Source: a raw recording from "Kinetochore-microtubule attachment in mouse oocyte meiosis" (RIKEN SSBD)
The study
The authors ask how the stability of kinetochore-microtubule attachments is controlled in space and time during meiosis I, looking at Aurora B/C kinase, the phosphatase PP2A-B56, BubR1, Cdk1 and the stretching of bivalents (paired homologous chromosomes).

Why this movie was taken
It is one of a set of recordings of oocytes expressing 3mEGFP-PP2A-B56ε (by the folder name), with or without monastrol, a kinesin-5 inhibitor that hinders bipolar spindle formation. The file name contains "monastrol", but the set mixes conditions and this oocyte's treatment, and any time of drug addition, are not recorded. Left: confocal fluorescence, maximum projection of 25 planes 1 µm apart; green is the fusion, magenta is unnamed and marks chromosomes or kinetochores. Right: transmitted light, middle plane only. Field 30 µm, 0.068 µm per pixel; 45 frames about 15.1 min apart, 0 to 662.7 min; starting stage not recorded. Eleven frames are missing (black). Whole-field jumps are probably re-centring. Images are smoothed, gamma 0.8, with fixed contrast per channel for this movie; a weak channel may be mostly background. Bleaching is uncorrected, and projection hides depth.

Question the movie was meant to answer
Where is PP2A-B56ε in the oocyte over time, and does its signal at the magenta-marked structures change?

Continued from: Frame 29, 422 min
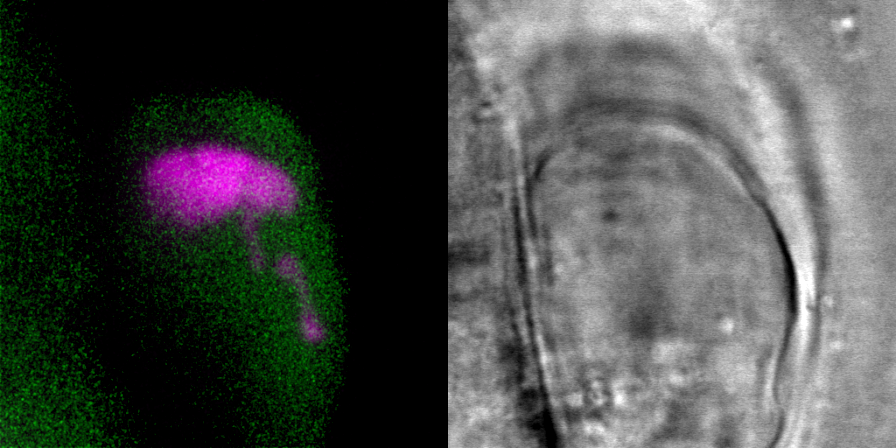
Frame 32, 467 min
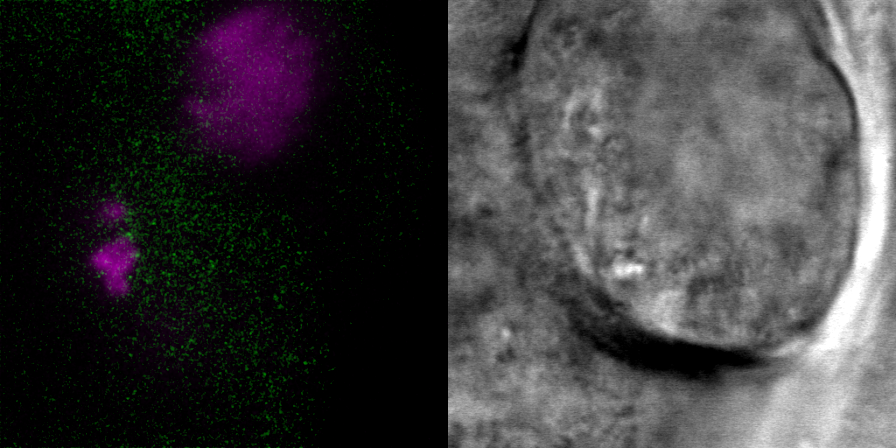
The polar body's chromatin looks looser and wider than at 422 min, but how much of this is real is uncertain. The dense 10 by 5.5 µm mass became a paler, rounder body at 452 min, and by 467 min it is a hazy oval about 9 by 11 µm. It may be decondensing after division. However, the polar body's diffuse PP2A-B56ε faded by roughly 85% over the same interval, which points to the lobe lying deeper or near the edge of the imaged volume, where chromatin would also blur. The trailing strands are gone by 452 min, leaving only a small bump on the mass, so they may have been drawn in or turned out of view.

Compact, brighter chromatin, about 3 by 4 µm with a smaller piece beside it, has now come into view near the boundary with the oocyte, with much crisper edges. It may be part of the oocyte's own set, kept condensed for meiosis II, but projection leaves open a lagging piece in the polar body.

Faint PP2A-B56ε spots edge this chromatin, perhaps renewed kinetochore recruitment, but they barely exceed noise.

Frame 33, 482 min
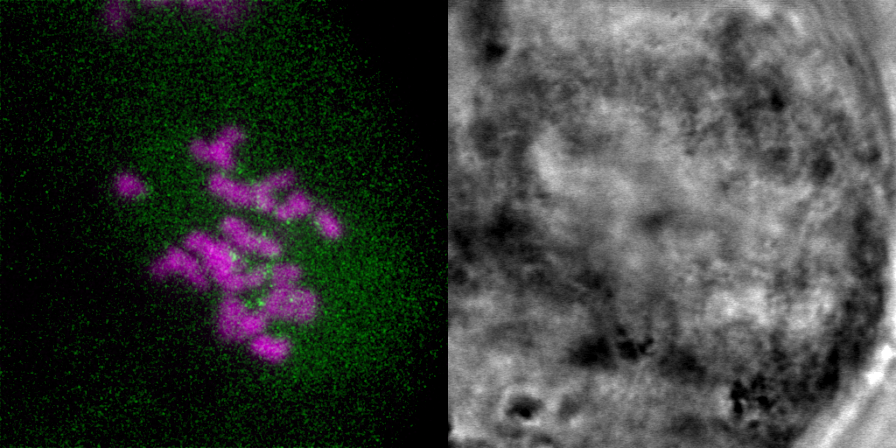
The oocyte has kept its own chromosomes condensed and is probably assembling a meiosis II spindle, having passed from meiosis I without rebuilding a nucleus. Re-centring has brought this set into view: short rods and ovals spread over about 10 by 16 µm, plus one piece some 5 µm to the side. They are probably dyads (paired sister chromatids) in prometaphase II, not yet aligned on a plate, although the total cannot be counted in projection. Paler chromatin cut off at the field's edge is probably the polar body's set.

PP2A-B56ε is concentrated again in small clusters at chromosome ends, mostly facing the middle of the group; the outlier's faint spot also faces inward. This supports the recruitment suspected at 467 min and suggests that release around anaphase was temporary, with the phosphatase returning as new attachments form. This set was out of view during anaphase, so its own loss and return were not followed. The brighter diffuse fusion shows that the 467 min dimming was mainly depth or position, not bleaching.

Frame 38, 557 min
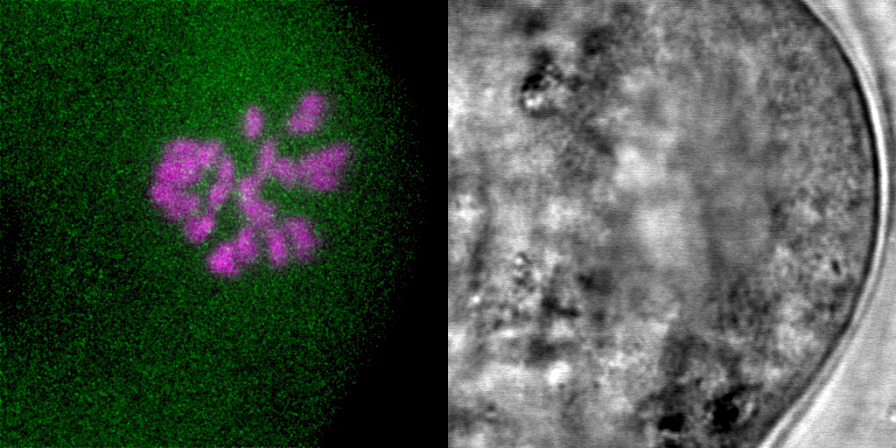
The oocyte's chromosomes stay condensed and keep rearranging in what is probably prometaphase II, still without a stable metaphase II plate. The outlier seen at 482 min is no longer isolated by 497 min. The set then opens into separate ovals at 512 min, and by 557 min it has shortened from about 16 to 12 µm and become rounder. Several rods now radiate from a common centre, beside a cluster with a central hole. Kinetochores drawn inward with arms outward could produce this on a spindle viewed along its axis or on a monopole. The granule-poor zone around them probably marks the spindle, but its poles are unseen.

The returned PP2A-B56ε clusters fade: their height above local cytoplasm is about halved by 497 and 512 min and barely exceeds noise at 557 min, with only faint spots near the centre. The diffuse fusion brightens over the same period, so bleaching or poorer imaging is an unlikely cause; renewed release is probable, though crowding and orientation may contribute.

The neighbouring chromatin, probably the polar body's set, shows elongated, branched pieces at 497 and 512 min, paler than the oocyte's chromosomes but with edges that sharpen by 512 min, before leaving view. This is not the smooth, round form expected of a re-formed nucleus, so it weakens the earlier suggestion of decondensation.

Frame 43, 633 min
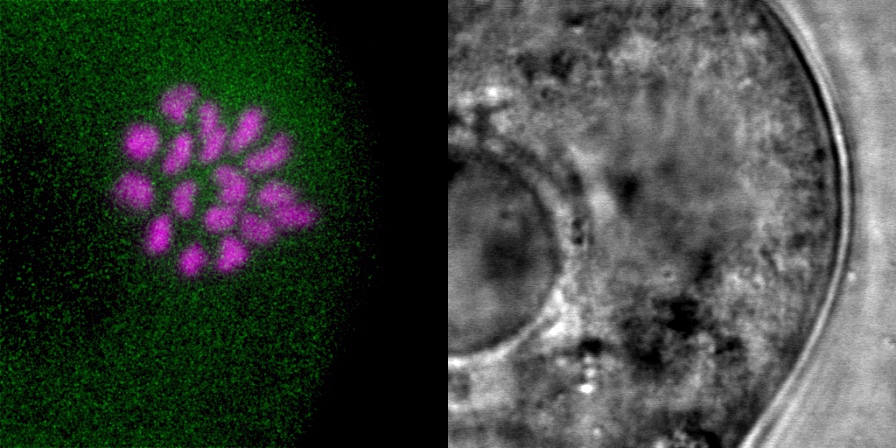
The oocyte's chromosomes have probably settled into a metaphase II plate seen along the spindle axis. The radiating rods and dense cluster of 557 min have resolved by 602 min into mostly separate short ovals. Through 633 min they stay within a rounded array about 13 µm across, becoming more evenly spaced. About 17 to 20 bodies can be discerned, with some overlap, close to the 20 dyads expected. Chromosomes fill the centre as well as the rim, so the monopole raised at 557 min looks less likely, although a dome of chromosomes around a pole could project similarly. No anaphase or second polar body is visible, as expected for an unfertilised oocyte held in metaphase II, usually by Emi2 inhibiting the APC/C.

PP2A-B56ε shows no clusters above noise across these frames, while the diffuse fusion stays well above its 482 min level. This continues the fading seen by 557 min. Overlap with chromatin cannot hide the fusion, which is imaged in its own channel, so little phosphatase seems concentrated at these kinetochores, although weak recruitment below noise is possible.

A smooth body about 14 µm across, now in focus near the chromosomes, is probably a vacuole.

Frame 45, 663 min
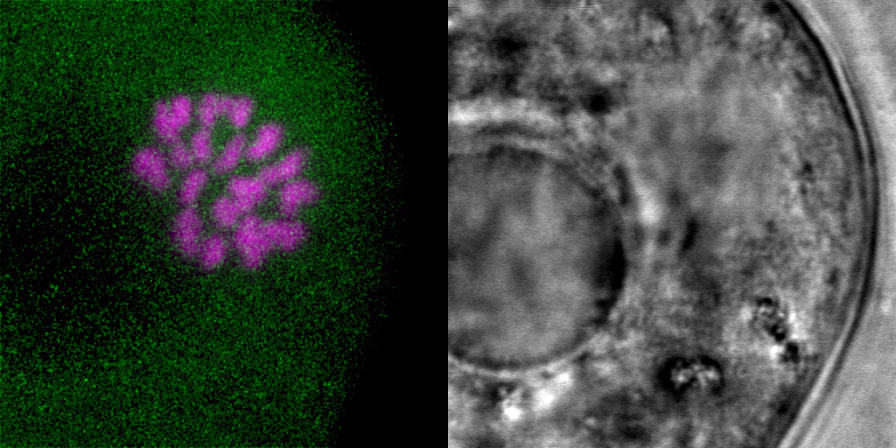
The oocyte is probably holding in metaphase II: its chromosomes stay within one rounded array about 12 to 13 µm across, with no anaphase and no second polar body in view. They are not locked in place. The even spacing at 633 min gives way by 648 min to denser clusters with a gap between them, and by 663 min the gap has partly closed while several neighbours touch. Individual chromosomes probably still shift within the plate as attachments are adjusted, though a slight spindle tilt could produce the same overlaps. "Settled" was therefore somewhat strong at 633 min, and without labelled poles a bipolar spindle remains an inference.

PP2A-B56ε still forms no distinct clusters on the chromosomes, while the cytoplasmic fusion remains. In meiosis I the clusters faded slowly and stayed detectable for about five hours, until anaphase; in meiosis II they became undetectable within about two hours of being seen. Release is the likely reason, since the diffuse fusion persists, but weaker recruitment below the noise cannot be excluded.

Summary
The oocyte went from intact nucleus to probable metaphase II, halving its chromosomes once. Its nucleolus and chromatin shell were gone by 75 min, leaving condensed bivalents with PP2A-B56ε at their kinetochore ends. From 75 to 241 min the bivalents gathered, loosened and reshuffled. Some were stretched with the phosphatase at opposite ends, suggesting biorientation; others turned both kinetochore regions the same way. From 256 to 361 min they held a compact array about 10 to 12 µm wide, probably a broad metaphase I plate, while it drew away from a vacuole and neared the cortex, as in spindle migration. In other work, Aurora B/C destabilises wrong attachments and PP2A-B56 opposes it (PMC7072534). That balance probably shaped the rearrangement, although neither kinase nor microtubules are labelled. Anaphase probably began between 361 and 377 min, and a polar body with chromosomes was present by 392 min, so a bipolar spindle had evidently formed. The oocyte's own set stayed condensed, showed phosphatase clusters at 482 min, and formed a rounded array, probably a metaphase II plate, from 602 to 663 min.

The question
The movie largely answers this for one oocyte. PP2A-B56ε was diffuse and apparently excluded from the nucleus at 0 min, then formed kinetochore-region clusters by 75 min, on stretched and inward-facing bivalents alike. The brightest clusters were steady to 181 min, then faded to about half their height above local cytoplasm by 286 min and levelled off to 361 min. Diffuse fusion fell by only about a tenth, so bleaching alone does not explain it. At 377 min the clusters nearly vanished, and none were seen on polar-body chromosomes at 392 to 422 min. They reappeared on the oocyte's set at 482 min and were lost in noise by 602 min. Signal per identified kinetochore cannot be followed without a kinetochore marker. The decline is not universal: of three companion oocytes in the same set, one also lost clusters during meiosis I and two gained them. Treatments are unrecorded, so a monastrol effect cannot be judged.

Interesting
1. PP2A-B56ε clusters halved as the bivalents settled into a lasting array, before the sharper loss at anaphase. Kinetochore BubR1 may decline as attachments form, taking the phosphatase with it. Confidence in the fading is high, in its cause low, because companion oocytes differ. Labelling BubR1, a constant kinetochore protein and tubulin, with treatment recorded, would test this.

2. Thin chromatin strands with swellings trailed from the polar-body mass at 422 min and were gone by 452 min. They could be stretched arms of a lagging chromosome, caused by a late-corrected attachment or persistent linkage. The strands are clear, their cause uncertain. Tracking labelled centromeres through anaphase, then counting chromosomes in both cells, would help.

3. The polar-body chromatin looked hazy at 452 and 467 min while the oocyte's was condensed, so cell-cycle state might diverge after division. Confidence is low: the lobe's fusion dimmed at the same time, suggesting depth blur, and branched, better-defined pieces were seen by 512 min. A Cdk1 activity sensor, lamin and viability markers in both cells, imaged through the whole depth, would test it.

